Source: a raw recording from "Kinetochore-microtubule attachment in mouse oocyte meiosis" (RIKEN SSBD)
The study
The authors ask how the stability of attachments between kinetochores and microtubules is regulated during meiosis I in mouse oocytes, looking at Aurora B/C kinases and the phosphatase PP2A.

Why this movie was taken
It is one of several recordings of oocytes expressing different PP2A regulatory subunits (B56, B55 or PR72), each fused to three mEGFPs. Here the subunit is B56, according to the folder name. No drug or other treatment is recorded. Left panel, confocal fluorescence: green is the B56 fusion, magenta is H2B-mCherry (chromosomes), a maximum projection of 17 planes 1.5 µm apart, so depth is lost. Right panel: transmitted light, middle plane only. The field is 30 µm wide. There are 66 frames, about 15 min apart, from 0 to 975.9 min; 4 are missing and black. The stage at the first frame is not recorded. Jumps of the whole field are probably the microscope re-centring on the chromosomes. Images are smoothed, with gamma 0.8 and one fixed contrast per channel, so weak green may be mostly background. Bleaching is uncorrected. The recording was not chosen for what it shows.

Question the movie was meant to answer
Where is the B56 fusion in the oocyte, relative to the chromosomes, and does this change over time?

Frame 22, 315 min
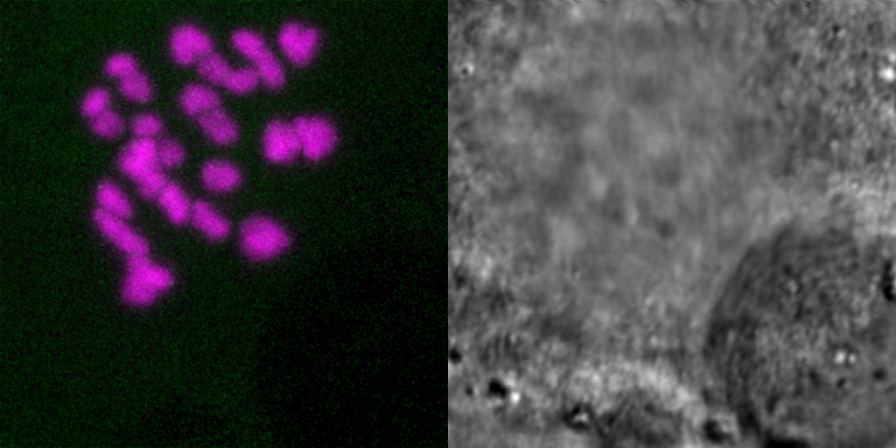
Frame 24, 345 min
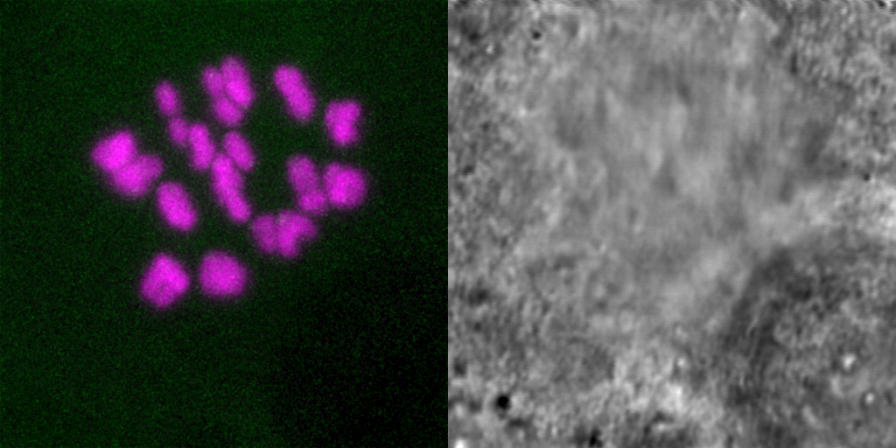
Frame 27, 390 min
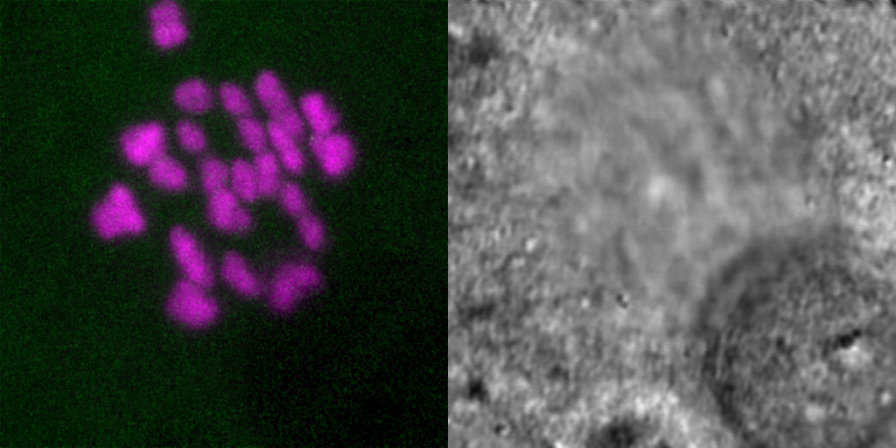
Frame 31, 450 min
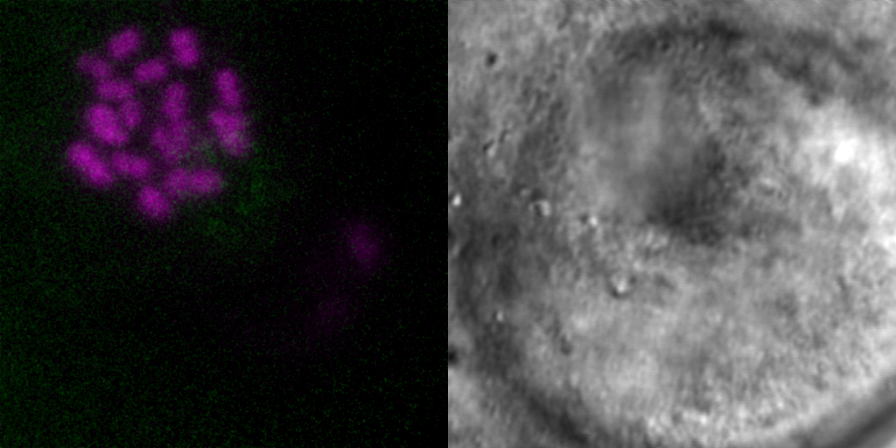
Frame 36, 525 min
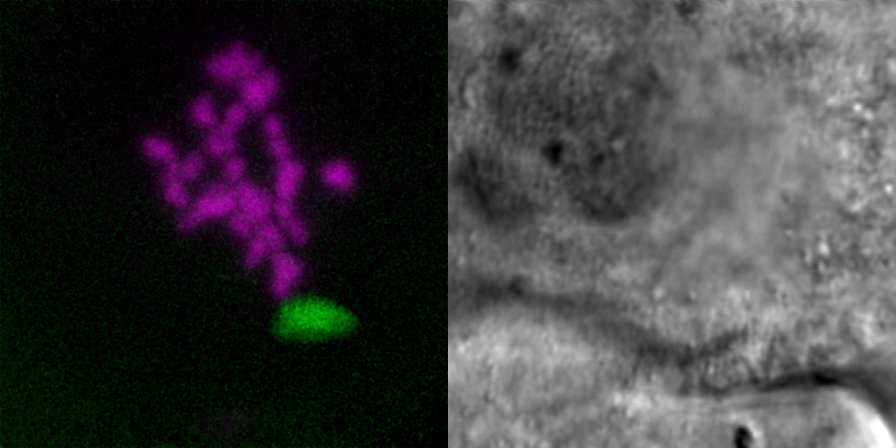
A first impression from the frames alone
Anaphase I begins with bivalents oriented but unplated, and with a probable polar outlier shortly before. Frames: at 345-405 min many bivalents are long, parallel and stretched, yet spread over about 17 µm, including along their shared axis. At 390-405 one lies about 5 µm beyond the group, roughly along that axis. Homologues have very probably parted by 450 and two sets are clear at 465. Long bivalent profiles argue against a strongly tilted plate, so the axial spread is probably real. Established knowledge: the mouse oocyte checkpoint can tolerate a few misaligned bivalents. Inference: here orientation may have been enough to permit anaphase without congression, and excess B56 might stabilise or silence attachments early. The fate of the outlier is not seen.

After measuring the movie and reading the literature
Scattered chromosomes before egg division: tilt or real?
Before this mouse egg cell divided, its chromosomes looked scattered and one pair lay outside the group, but the flattened images cannot tell true scatter from a lined-up plate seen at a slant, and the outlying pair is lost from view before the division.

The deciding test cannot be run: the data are maximum projections, so no bivalent has a z position. Flattening could by itself make a plate look scattered. Any verdict on "unplated" rests on proxies, and these disagree.

Seen: from 345 to 405 min the group spans 13-15 um along the bivalent axis and 16-17.5 um across it. At 390 and 405 min one bivalent lies 11.4-11.9 um out along that axis, 2.2-3.2 um beyond the group's edge. It is absent at 375 and 420 min; at 420 min a static outlier should still have shown its lower edge. It therefore moved in or out before the first possible anaphase frame. Two sets are visible at 450 min. Anaphase starting with that bivalent misplaced was not seen, in 0 of 1 oocyte.

For tilt: the axial/across ratio is 0.81-0.89, against 0.53-0.65 just before separation in two side-on siblings, and a tilt of 45-55 deg would produce 0.80-0.90. Spindle fibres in transmitted light are also less aligned with the chromosomes than in those siblings (0.19-0.27 against 0.25-0.43). Against tilt: bivalents are not measurably shortened (2.9-3.3 um against 2.7-3.5 um in L12). Side-on L7 has ratios up to 1.07 a little over an hour before it divides. L13 has a ratio of 0.81-0.88 with strong fibres. The round set after division is no safe guide, because the set separation it would imply is impossibly large (inference). I put tilt as main cause at 0.5 and real scatter at 0.4. The first reader's argument from long profiles thus keeps some force.

Across B56 oocytes, 2 of 4 look spread in the last frames before separation, and 2 of 4 have a detached bivalent within 45 min of it, one barely detached. PR72 L11 also shows spread and detached bodies, so neither is special to B56. That oocyte did not divide in the frames viewed.

Cause is untested. No mEGFP-only oocyte is present, no B55 or PR72 oocyte opened was seen to divide, and separation came no earlier than in the three B56 siblings. The nearest paper opened, PMC5665484, says that several misaligned bivalents do not change meiosis I timing; PMC3898714 agrees. Only a B56 effect would be new. The source paper could not be read; its abstract does not mention outliers.

A real but brief outlier, an unresolved spread and a known tolerance remain. A 3D track from 345 to 450 min would settle it.

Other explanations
1. Real axial scatter, bivalents oriented but unplated at 405-420 min (first reader). For: no measurable shortening, side-on L7 shows real scatter 60-105 min before its separation, L13. Against: weaker fibre alignment. As the main cause of the spread: about 0.4. Even then, congression between 405 and 450 min is not excluded; L7 went from 1.07 to 0.62 in 30 min.

2. Mixed or other geometry (curved plate, spindle turning): about 0.1.

3. Outlier only a peripheral plate member projected outwards: its centre at 11.4-11.9 um exceeds the roughly 8.7 um half-width. About 0.12. Display artefact or neighbour: about 0.03.

4. Excess B56 causes early stabilisation or silencing: untested. Separation was not earlier than in the 3 other B56 oocytes (about 435-450 min of recording against about 375, 345 and 405-420 min). Breakdown starts near 0-30 min in three of the four; L12 had broken down at its first frame. No mEGFP-only oocyte. About 0.05.

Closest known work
PMC5665484 (opened), nearest: says the mouse oocyte checkpoint appears unable to respond to small numbers of non-bioriented bivalents, and that several misaligned bivalents do not alter meiosis I timing (citing Lane 2012, Gui and Homer 2012 and others). Same: division despite misaligned bivalents. Different: no B56 expression. Left as new: only a possible B56 effect, which is untested here.

PMC3898714 (opened): meiosis I is unaffected by rare misaligned bivalents; its references include Lane 2012 (attachment, not alignment or tension, predicts timing; title only) and Gui and Homer 2012 (title only).

PMC7363986 (opened): cites Yoshida 2015 for stabilisation by PP2A-B56. Different: vitrified oocytes.

PMC3220673 (abstract opening only): its title says a single bivalent can inhibit cyclin B1 degradation, a contrary view.

Lane 2012 and Gui and Homer 2012 themselves were not opened.

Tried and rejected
- My first draft held tilt at 0.75, using chord length as a tilt measure. Side-on frames (L12 frame 18, L7 frame 20) also give short chords, and the autocorrelation test found no shortening; lowered to 0.5.
- PR72 L11 (ratio 1.17 to 0.60 in 30 min, frames 36-38) as a control for tilt: its fibres were already aligned at frame 36 (0.33), so that change is probably congression; withdrawn.
- Watershed counts: neighbours merge, 20 bivalents not verified.
- Hand-picked bivalent lengths: unstable angles; by 405-420 min they approach side-on values, which is against tilt.
- Chromatin area for the outlier's origin: 153.6 to 164.0 um2 from 375 to 390 min, inconclusive.
- Meiosis II counts: about 17-18 bodies plus a cluster, unresolved.
- Green signal at anaphase: confounded by a stage and focus jump.

